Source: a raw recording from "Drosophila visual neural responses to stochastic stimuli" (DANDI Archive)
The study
The authors alter ion channel expression in single cell types of the fly motion-detection circuit and ask how the timing of excitatory and inhibitory inputs relates to the speed tuning of the direction-selective neurons T4 (light edges) and T5 (dark edges). Tm3 is one of the excitatory inputs to T4.

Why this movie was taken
It belongs to a set comparing manipulated flies with genetic controls. This living female carries RNAi against the potassium channel slowpoke in Tm3. T4 and T5 in the optic lobe express GCaMP6f (brighter when calcium rises), imaged by two-photon at 930 nm. Left: fluorescence, fixed contrast. Right: dF/F against each pixel's 25th percentile in this clip, black -39.6% to white +170%, dim pixels damped. The clip covers 0 to 59.69 s, raw frames 1-780 of 12762, four averaged per frame (about 0.31 s), assuming the stated 13 Hz; the series header says 3 Hz. Visual stimuli were used in the session, but what was shown here and when is not stored. Stored frames appear already motion-corrected, so black margins and jumps are possible; stripes or uniform flicker are probably stray stimulus light. No scale; orientation uncertain.

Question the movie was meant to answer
Does calcium in T4/T5 neurons change during the clip, and if so where and when?

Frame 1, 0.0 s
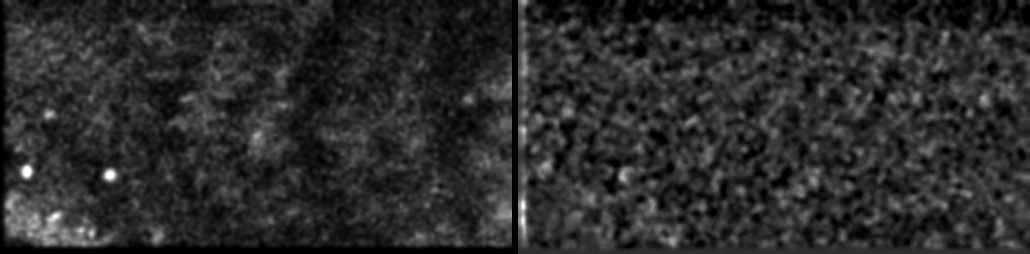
T4 and T5 are the first strongly direction-selective neurons in the fly's motion pathway, and their GCaMP6f here reports calcium rising when they are excited. From other work, T4 dendrites in the medulla compare excitation from Mi1 and Tm3 with spatially offset, differently timed inhibition, while T5 does the equivalent for dark edges in the lobula. Both send axons to four lobula plate layers, sorted by preferred direction. Slowpoke is a calcium- and voltage-gated potassium channel that helps repolarise neurons, so its knockdown in Tm3 probably changes the time course of one excitatory input to T4, and with it T4's speed tuning. T5 lacks that direct input.

At the start, the neurons show no coordinated calcium response. The labelled tissue glows dimly and patchily, as intermingled fine neurites would at resting calcium, with darker bands perhaps separating neuropil regions, and one corner patch is brighter. In dF/F, I see only fine speckle, most likely photon noise. The few compact bright spots could be strongly labelled neurites, small somata or autofluorescent material; the crescent beside one suggests slight movement rather than calcium entry, and the bright edge strip is probably a registration margin. Brightness alone cannot separate T4 from T5.

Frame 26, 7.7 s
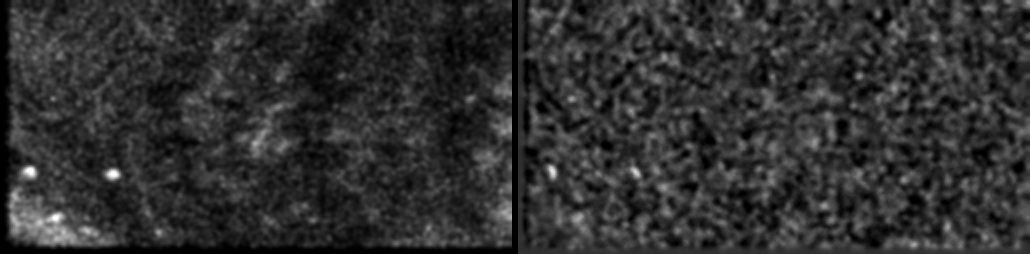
T4 and T5 still show no calcium response that stands out from noise; what changes over these eight seconds is mainly the position of the brain. In dF/F the two compact spots brighten only along the same flank, as paired crescents, at about 3.7 s and again by 7.7 s, while their fluorescence bodies shift slightly the same way. Two separate structures would hardly gain calcium along matching edges, so the tissue has probably moved by a fraction of a spot's width, from breathing, muscle or gut movement in the living fly.

A thin curved line also appears in dF/F near the inner spot at 3.7 s, with dark flanks, and is gone by 5.2 s. I read it as a fine process or tissue boundary moving sideways or through focus, although a brief neurite signal cannot be fully excluded. The broader neuropil and the bright corner patch stay near baseline, so any drive reaching these cells is too weak or too local to detect here.

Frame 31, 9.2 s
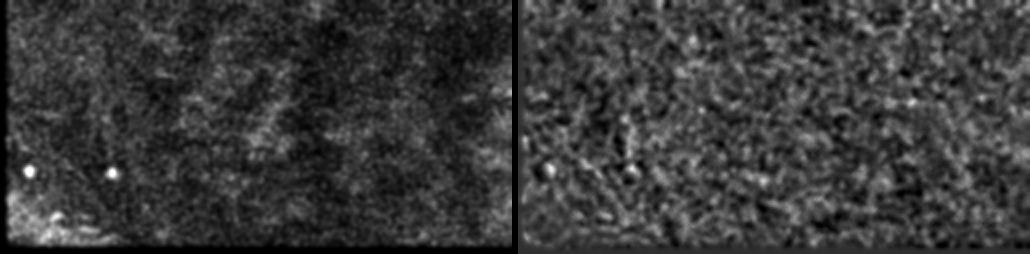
T4 and T5 still show no sustained calcium response, but a stimulus has probably begun. From about 7.7 s the signal climbs by the same amount in bright and dark tissue alike, which calcium in labelled neurites would not do. It is most likely stray light from a brightening screen, perhaps a light edge entering the visual field. The imaged cells stay quiet, as expected if that edge has not yet reached their receptive fields.

The brain also moves. At about 8.9 s both compact spots shift together and gain bright and dark sides in dF/F, while fine parallel streaks appear across the nearby neuropil. These paired edges fit labelled processes sliding against their own baseline, and most of the streaking fades within a third of a second, which suits a twitch or pulsation of the living fly. The thin line that returns beside the inner spot at 9.2 s, with a dark flank, is probably a moving process too.

One small patch in the brighter central neuropil rises faintly at 8.3 s and is lost by 8.6 s. It could be a few terminals briefly active, but a single weak rise with no sequel cannot be told from noise or a focus change.

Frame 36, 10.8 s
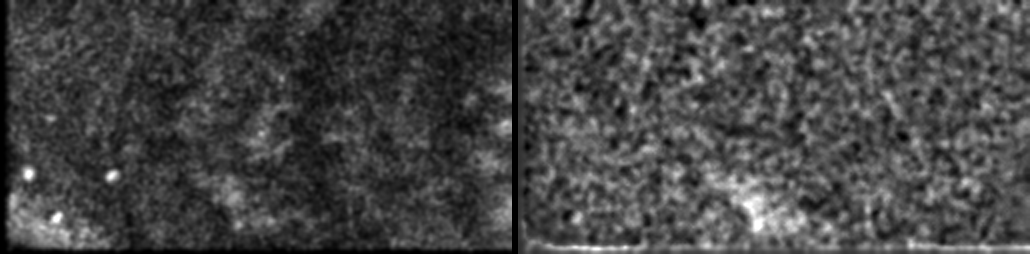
A local group of T4 and/or T5 neurites now shows the first convincing calcium rise of the clip. Two small foci brighten at the near margin of the imaged neuropil at 10.5 s. By 10.8 s they have become a broad, irregular patch reaching inward toward the central neuropil, where fluorescence nearly doubles over its resting level. The stray light has meanwhile climbed evenly everywhere to about half its eventual height; the patch stands on top of that, so it is not a flash or general arousal of the whole population.

The patch has no matching dark flank, unlike the paired edges around the compact spots from 9.8 to 10.5 s, which again mark movement, and it remains when that movement is allowed for.

T4/T5 arbors are retinotopic in other work, and T4 answers brightening edges while T5 answers darkening ones (PMC5582866). A light edge reaching one part of the visual field would excite neighbouring columns like this, so T4 is the likelier source. The inward growth may be sequential recruitment or simply accumulating calcium. Without matched controls, it reveals nothing about the slowpoke knockdown.

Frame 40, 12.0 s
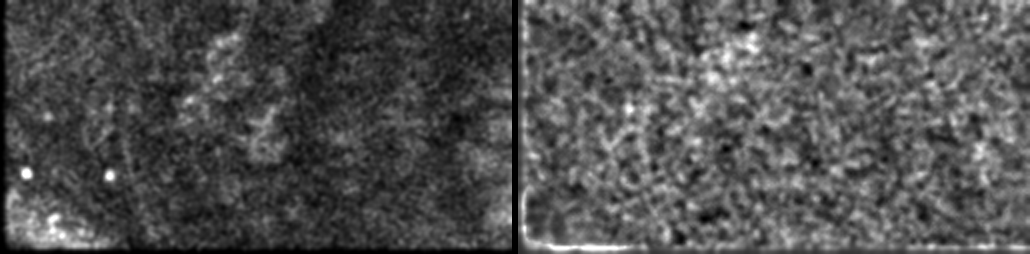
A wave of calcium is now passing through T4 and/or T5 arbors, with neighbouring neurites excited one after another. The patch leaves the near margin of the neuropil, is compact and strongest farther inward at 11.1 s, becomes a broken ring beyond that at 11.4 s, then an oblique band at 11.7 s, and is a weaker patch farther along at 12.0 s. Each site roughly doubles its fluorescence and returns close to baseline within one or two frames, compatible with brief excitation reported by a fast indicator. The neighbouring central strand joins more weakly at 11.7 to 12.0 s.

This supports sequential recruitment over the accumulating calcium I offered earlier. The compact spots shift only slightly, so brain movement cannot carry the patch this far. Curved fibres beside the inner spot also brighten one after another from 11.4 s, in step with the wave and more than movement alone explains, so they are probably active neurites, perhaps axons of the same cells.

The stray light is still climbing evenly across the tissue, which points to a light edge still sweeping the visual field. That makes T4 the likelier responder (PMC5582866), though neither the edge nor the cell type is seen directly.

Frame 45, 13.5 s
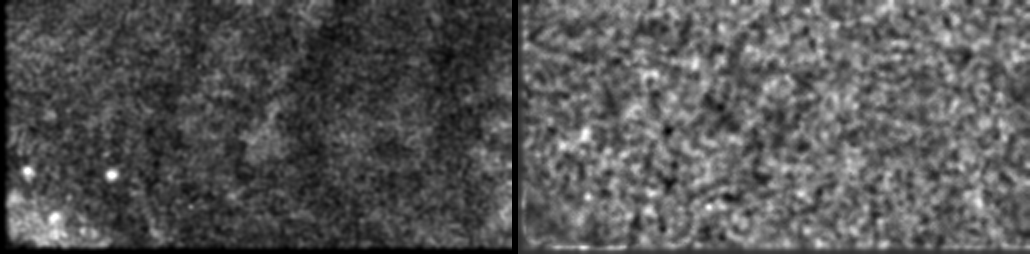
The T4/T5 calcium wave leaves the imaged tissue over this interval, and the arbors return to rest. The last active patch, in the inner neuropil, breaks up by 12.3 s into a few fragments at the far margin. Little stands out there at 12.6 s, and from 12.9 s dF/F is back to speckle. The central strand, which had joined the wave weakly, is also back near its baseline, so the brightness it keeps is resting label.

Fine parallel streaks at 12.3 s mark a brief brain movement, so the fragments' exact shape is unreliable.

Stray light goes on climbing evenly until about 13.5 s, after the last patch has gone. The light edge was therefore probably still moving, and the front most likely passed to columns outside the imaged area rather than stopping. The lighter dF/F across the whole field is this light, not a calcium plateau. Neither lasting activity nor a second wave follows, which fits transient drive through each column. The decay also includes indicator kinetics, so it does not show how slowpoke loss in Tm3 alters timing.

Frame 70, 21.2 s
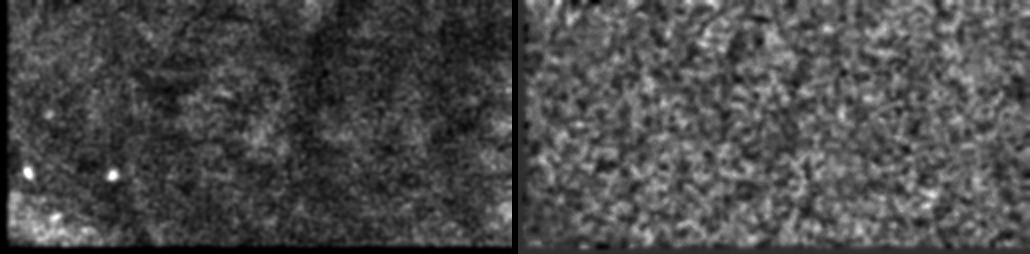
T4 and T5 stay at rest after the wave; no local calcium rise appears between 13.5 and 21.2 s. The stray light stays high and steady until about 19.7 s, as if the screen were uniformly bright, and then starts to fall. The silence under constant light fits neurons that are driven by moving contrast rather than by brightness itself. The falling light probably means a dark edge has begun to sweep in, without yet reaching the columns imaged here. The oblique strands in the central neuropil remain visible in raw fluorescence without a matching dF/F rise, which supports reading them as resting label.

The clear local events are mechanical. The brain shifts at 13.8 to 14.2 s and more strongly at 16.9 to 17.2 s, when both compact spots move together toward the inner neuropil, each with a dark outer and bright inner side, and the process beside the inner spot shows the same pairing. Streaks cross much of the tissue too, so the brain probably moved almost as a unit. It is back by 17.5 s, and that quick recovery suits a muscle twitch or other body movement better than steady drift.

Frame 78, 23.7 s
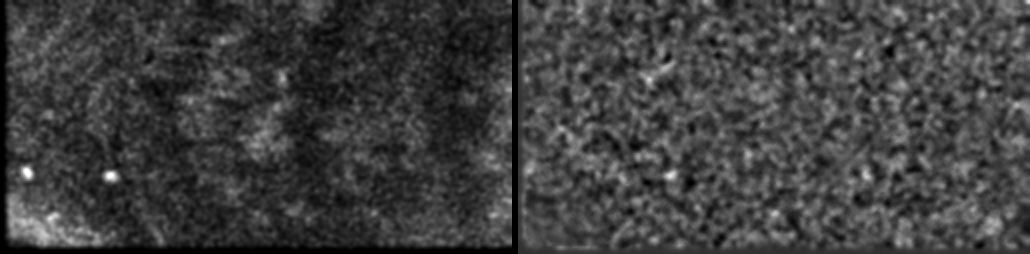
T4 and/or T5 neurites may give a faint response to a dark edge, but no clear wave forms. The stray light falls unevenly through this interval, so a dark edge is probably sweeping the visual field. With the even change in light set aside, two weak patches stand out at 23.4 s, one where the first wave was strong at 11.7 s and one on the central oblique strands, rising by about a third and a quarter. The strands look crisper in raw fluorescence then as well. The brain hardly moves at that moment, and the pattern resembles the first wave's more than speckle usually does, but it lasts one frame and is near the limit of detection. Other flies of the set, controls included, respond strongly from about 22.8 s, which makes a weak T5 response plausible (T5 answers darkening edges, PMC5582866).

The brain still jitters: fine paired lines appear near the inner compact spot at 21.5 s, and that spot darkens within a brighter surround at 22.2 s. The short streak and small dot of 23.7 s could be a moving process or noise, and I do not count them.

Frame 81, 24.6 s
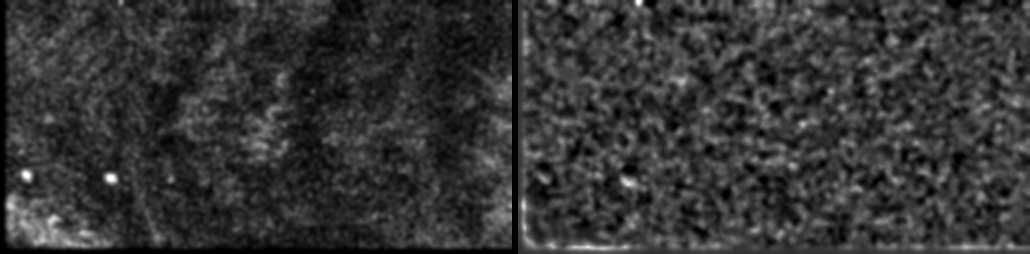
T4 and T5 return to rest while the brain makes a quick back-and-forth movement. At 24.0 s both compact spots shift together toward the inner neuropil, with dark outer and bright inner sides in dF/F. The offset grows slightly by 24.3 s, then reverses by 24.6 s, when the bright sides lie toward the bright corner patch, so the tissue also moved along a second axis. A fine process near the inner spot fades from view during the shift and reappears at 24.6 s, suggesting some change of focus too. A twitch or visceral movement is the probable cause.

The stray light keeps falling toward its dark level, so the dark edge is probably still crossing the screen. The faint patches of 23.4 s are not followed by a travelling front. The small foci beyond the oblique strands at 24.0 s coincide with the movement and do not stand out once it is allowed for, so they are probably displaced label. A bright point at the tissue margin at 24.6 s is probably labelled material moved into view. The dark edge thus drives these cells weakly at most, whereas other flies of the set respond clearly up to about 24.0 s; weak label or an unfavourable plane could explain the difference.

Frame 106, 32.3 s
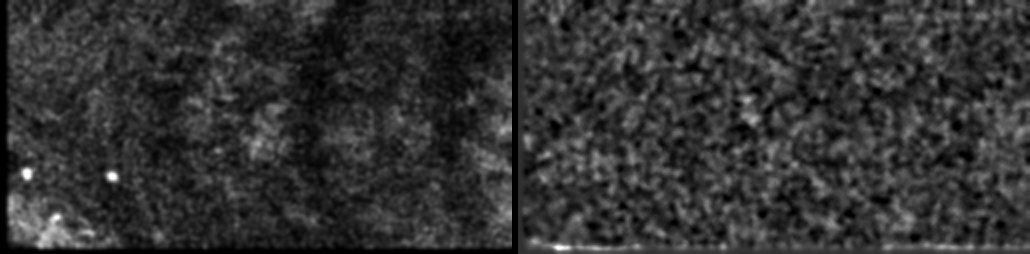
T4 and T5 remain at rest through these eight seconds, with no travelling front or sustained calcium rise. The stray light reaches its low level by about 25.5 s and stays there until about 32 s, so the screen was probably dark and still. These neurons have no moving contrast to detect, and their silence fits that. A faint small patch stands out beside the central oblique strands in dF/F at 32.3 s, just as the light begins to rise again. It barely exceeds the speckle, so I leave it open as a possible start of a response.

The brain is steadier: the compact spots almost hold position and lack the strong paired edges of the last twitch. A point within the bright corner patch is distinct at 29.8 and 32.3 s but weaker between. Small focus shifts of labelled material probably explain this, although local calcium cannot be excluded.

Activity absent under both steady bright and steady dark, and present while the light was changing, favours a visual drive for the first wave over a spontaneous rhythm.

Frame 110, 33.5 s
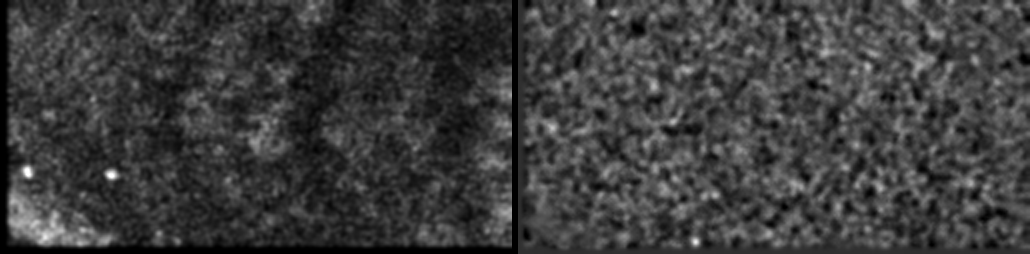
T4 and T5 mostly stay at rest as a second stimulus begins, but a small group of their neurites is briefly excited at 33.2 s. The stray light has been rising evenly since about 32.3 s, as it did before the first wave, so another light edge is probably entering the visual field. A compact dF/F patch then appears at the far margin, on the side where the first wave left, over a strand beside the dark band that borders the central neuropil. Its fluorescence rises by roughly three quarters. There is at most a trace of it at 32.9 s, and it is lost by 33.5 s.

The compact spots sit almost where they did at 32.3 s and show no paired edges, and the patch is far broader than the speckle, so sideways movement is a poor explanation. A brief local calcium rise is likely, and the brightening light makes T4 the likelier source, though one frame alone does not show a front.

The faint central patch at 32.3 s did not grow, so it was probably noise. The isolated points at 32.9 s last one frame and are too small and brief to count as neurite responses.

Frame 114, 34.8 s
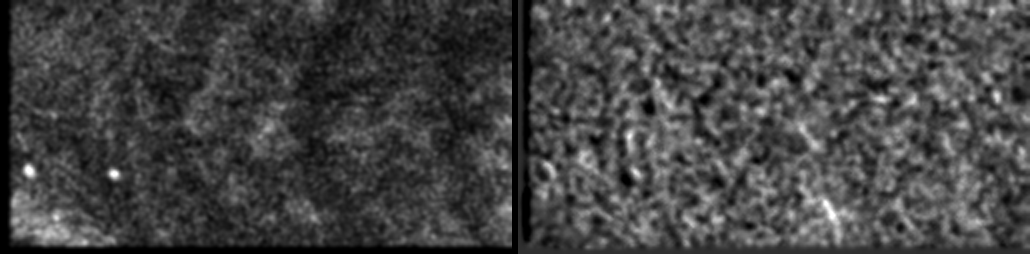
T4 and/or T5 neurites carry a second, weaker calcium wave. At 33.8 s an oblique patch rises above baseline over the central strands, whose raw fluorescence brightens too. By 34.2 s it is brightest there, raised by about half, at 34.5 s a broken patch appears beyond their lower end, and at 34.8 s activity stands near the tissue margin, while the central strands dim again. The patch at 33.2 s, at the opposite margin, is its earlier position, so the front has run from the far margin to the near one, opposite to the first wave.

The compact spots barely move through 34.2 s, so displacement does not explain these steps. By 34.8 s the brain has shifted and the spots have paired edges, so the sharp edges of the thin streaks owe something to moving processes. A compact patch at the margin remains when the shift is allowed for, so it is probably the front's last position.

The stray light rises throughout, so a light edge, probably travelling the other way across the eye, again recruits columns in turn. The strands used lie beside those of the first wave. Neurons preferring the opposite direction end in different lobula plate layers in other work (PMC5582866), which could explain that offset.

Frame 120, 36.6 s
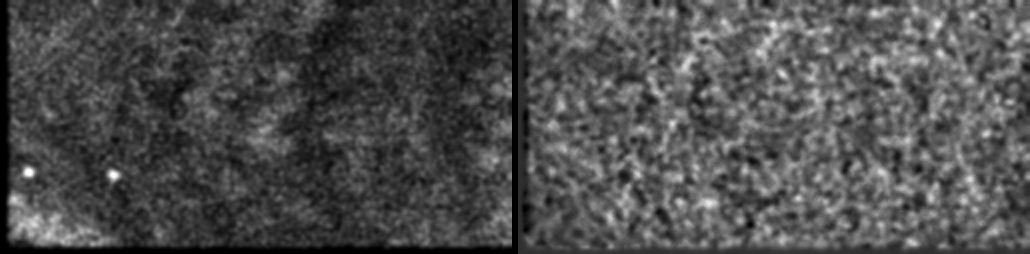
T4 and T5 return to rest, and the second wave leaves no visible after-activity. By 35.1 s neither the patch at the near margin nor the thin streaks of 34.8 s remain. The streaks' sharp edges went with the brain shift, but the patch beneath them was probably the front leaving the imaged area, as the first wave did on the other side.

The brain then swings the other way: at 35.4 s both spots have bright outer and dark inner sides, opposite to 34.8 s, and by 36.3 s they are nearly back in place. This rebound suits a brief body movement.

The central oblique strands stay visible in raw fluorescence without a matching local dF/F rise, as expected of resting label. The stray light pauses near 35 s and then climbs again, so dF/F looks diffusely raised across the tissue by 36.6 s. The rise is even and equally large in dark tissue, so it is light from the screen and not weak, widespread excitation. The edge is probably still moving but has passed the columns imaged here.

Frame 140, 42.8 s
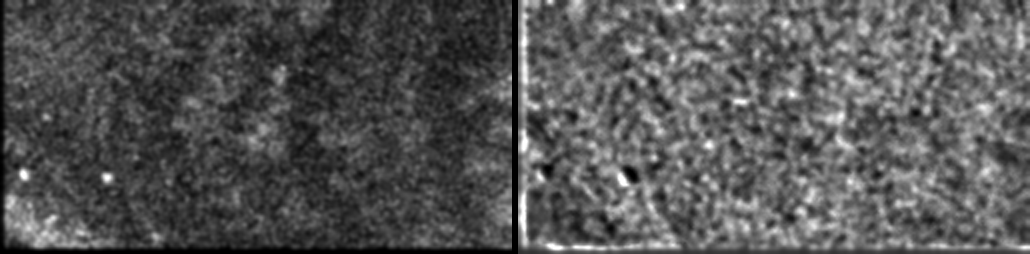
T4 and T5 stay at rest over these six seconds, with no travelling front or sustained calcium rise. The stray light finishes rising by about 37.2 s and then holds steady, so the screen was probably uniformly bright and nothing moved to drive the cells. The same silence followed the first light edge. The diffuse elevation of 36.6 s is part of this light. The central oblique strands vary slightly in raw fluorescence without a matching dF/F patch, again suggesting resting label.

The brain, by contrast, is restless. At 36.9 to 37.2 s it makes the largest displacement so far: both compact spots gain dark outer and bright inner sides, the fine process beside the inner spot shows the same pairing, and streaks cross the tissue, yet all this is gone by 37.5 s. A smaller shift the same way follows at 39.1 to 39.4 s. By 42.8 s the brain has moved outward instead, with bright outer and dark inner sides, as in the 35.4 s rebound. Twitches or visceral movements are the probable cause. A short central streak in dF/F at 42.8 s coincides with this shift, so it is weak evidence for calcium entry.

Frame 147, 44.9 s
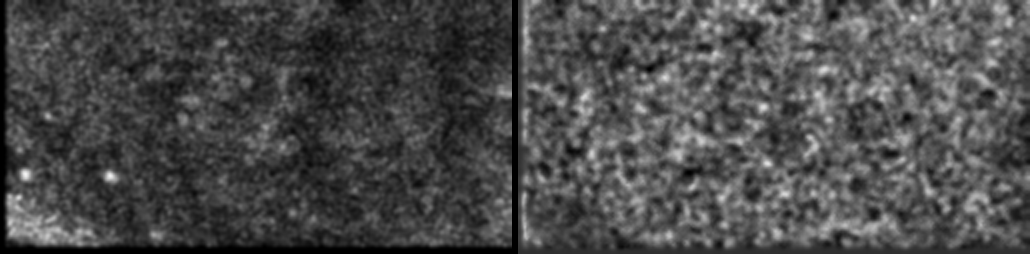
T4 and T5 stay at rest, with no travelling front or sustained calcium rise in these two seconds, although a stimulus probably starts. From about 44 s the stray light begins to fall evenly across the tissue, as it did about 24 s earlier, so a dark edge has probably entered the visual field without yet reaching the imaged columns. The central streak of 42.8 s is gone by 43.1 s as the brain starts to move back, so it was probably movement or noise. The central oblique strands look crisper in raw fluorescence at 43.4 to 43.7 s and again at 44.6 s, and softer at 44.9 s, yet no matching patch rises in dF/F. Resting label passing slightly in and out of focus explains this better than excitation.

The outward shift largely reverses by 43.4 s: both compact spots lose their paired edges, as expected after a brief body movement. A smaller displacement follows at 44.6 s, when those edges and fine streaks return, and it is mostly over by 44.9 s.

A loose cluster of slightly raised points stands out at 44.9 s in the neuropil on the compact-spot side. It barely exceeds the speckle and has no clear raw counterpart, so I do not count it as a response.

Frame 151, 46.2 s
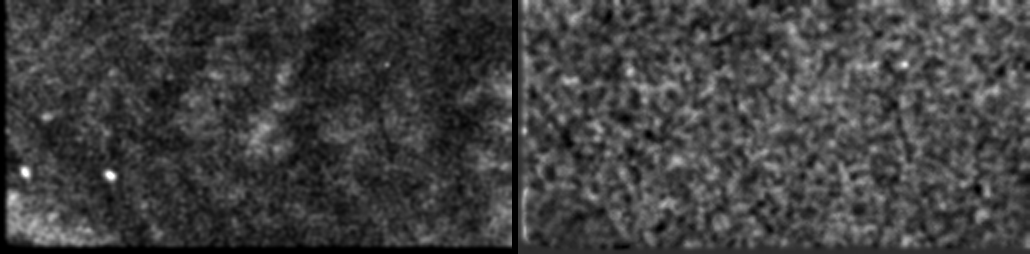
T4 and/or T5 neurites along the central oblique strand are probably excited, and the activity moves along it. With the even fall of light set aside, a faint focus at 45.2 to 45.5 s near the strand's upper part grows by 45.8 s into a bent streak, where fluorescence rises by more than half. By 46.2 s weaker activity lies over both its upper part and its lower end. The front runs in the same direction and over nearly the same strands as the wave near 34 s.

The compact spots are displaced slightly at 45.5 and 45.8 s and the inner one looks softer, so focus may contribute. The streak remains when the sideways shift is allowed for, however, and its onward movement is hard to get from a small focus change.

The stray light is falling quickly, so a dark edge is probably sweeping the visual field. T5 rather than T4 answers darkening edges in other work (PMC5582866), so T5 is the likelier source. T5 receives no direct Tm3 input, so its response would not be the one expected to change with slowpoke loss there.

The loose cluster of 44.9 s is gone by 45.2 s, supporting its reading as noise.

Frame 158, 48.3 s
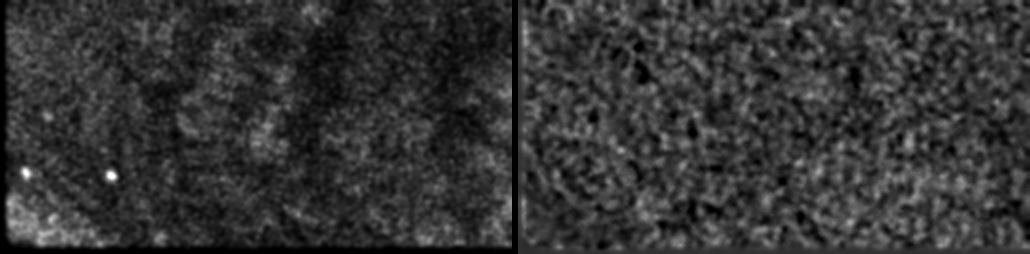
T4 and/or T5 neurites carry the weak front a little farther, then fall silent. At 46.5 s two patches stand above the speckle once the falling light is set aside, one near the lower end of the central strands and one across the dark band. The curved patch at 46.8 s lies farther toward the near margin, and a last trace beyond it is seen at 47.1 s. By 47.4 s nothing stands out. Each step is faint, but together they continue the movement that began at the upper strand, so the curved patch is better read as part of a wave than as isolated noise. Neurons of the other flies, controls included, also respond to the falling light around this time.

A dark edge passing over neighbouring columns is the likeliest drive, with T5 the likelier responder; the pause of the light level near 46.5 to 47.4 s shows only that the screen's output to the detector changed unevenly.

The compact spots move little, though faint curved lines near the inner one at 48.3 s suggest slight displacement. The darker dF/F by then is the stray light continuing to fall, so it says nothing about resting calcium.

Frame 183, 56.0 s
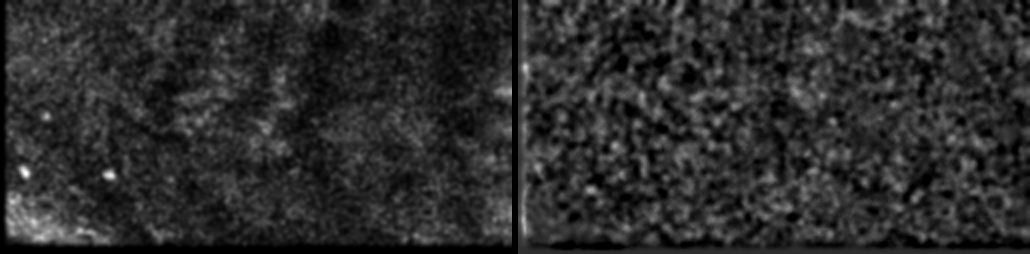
T4 and T5 stay at rest over these eight seconds, with no travelling front or sustained calcium rise. The diffuse lightness of dF/F still present at 48.3 s drains away evenly, reaching its low level by about 49.5 s and staying there. It is the end of the fall in stray light, not weak excitation of the neuropil. The screen was probably dark and still from then on, and silence under an unchanging screen matches the earlier steady periods, bright or dark.

A faint patch stands out at 56.0 s near the upper central strand, but it barely exceeds the speckle and has no precursor at 54.8 s. The strand looks smooth at 49.5 s and more broken from 53.5 s, probably because labelled neurites shift slightly through focus. The compact spots almost hold position, so the quiet is not hidden by large brain movement.

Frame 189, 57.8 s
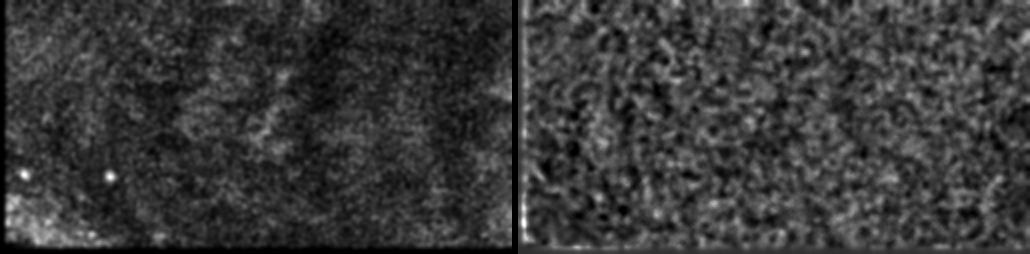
T4 and T5 stay at rest over these two seconds, with no travelling front or sustained calcium rise, but a third light stimulus probably begins. From about 56.6 s the stray light rises evenly, as it did before the waves near 11 and 34 s, which were also preceded by two to three quiet seconds or less. By 57.8 s this light makes dF/F diffusely lighter, so that change is not weak excitation. The faint patch near the upper central strand at 56.0 s is gone by 56.3 s, so it was probably noise. The central strand softens at 57.2 to 57.5 s and looks crisp again at 57.8 s without a matching dF/F patch, again suggesting resting label passing through focus.

The brain does shift slightly. A small third spot near the outer compact spot is clear at 56.0 s, fades by 56.6 s and is lost from 57.2 s, while the inner spot flattens at 57.5 s and is round by 57.8 s. The bright tissue margins from 57.2 s are also probably a registration effect of this shift.

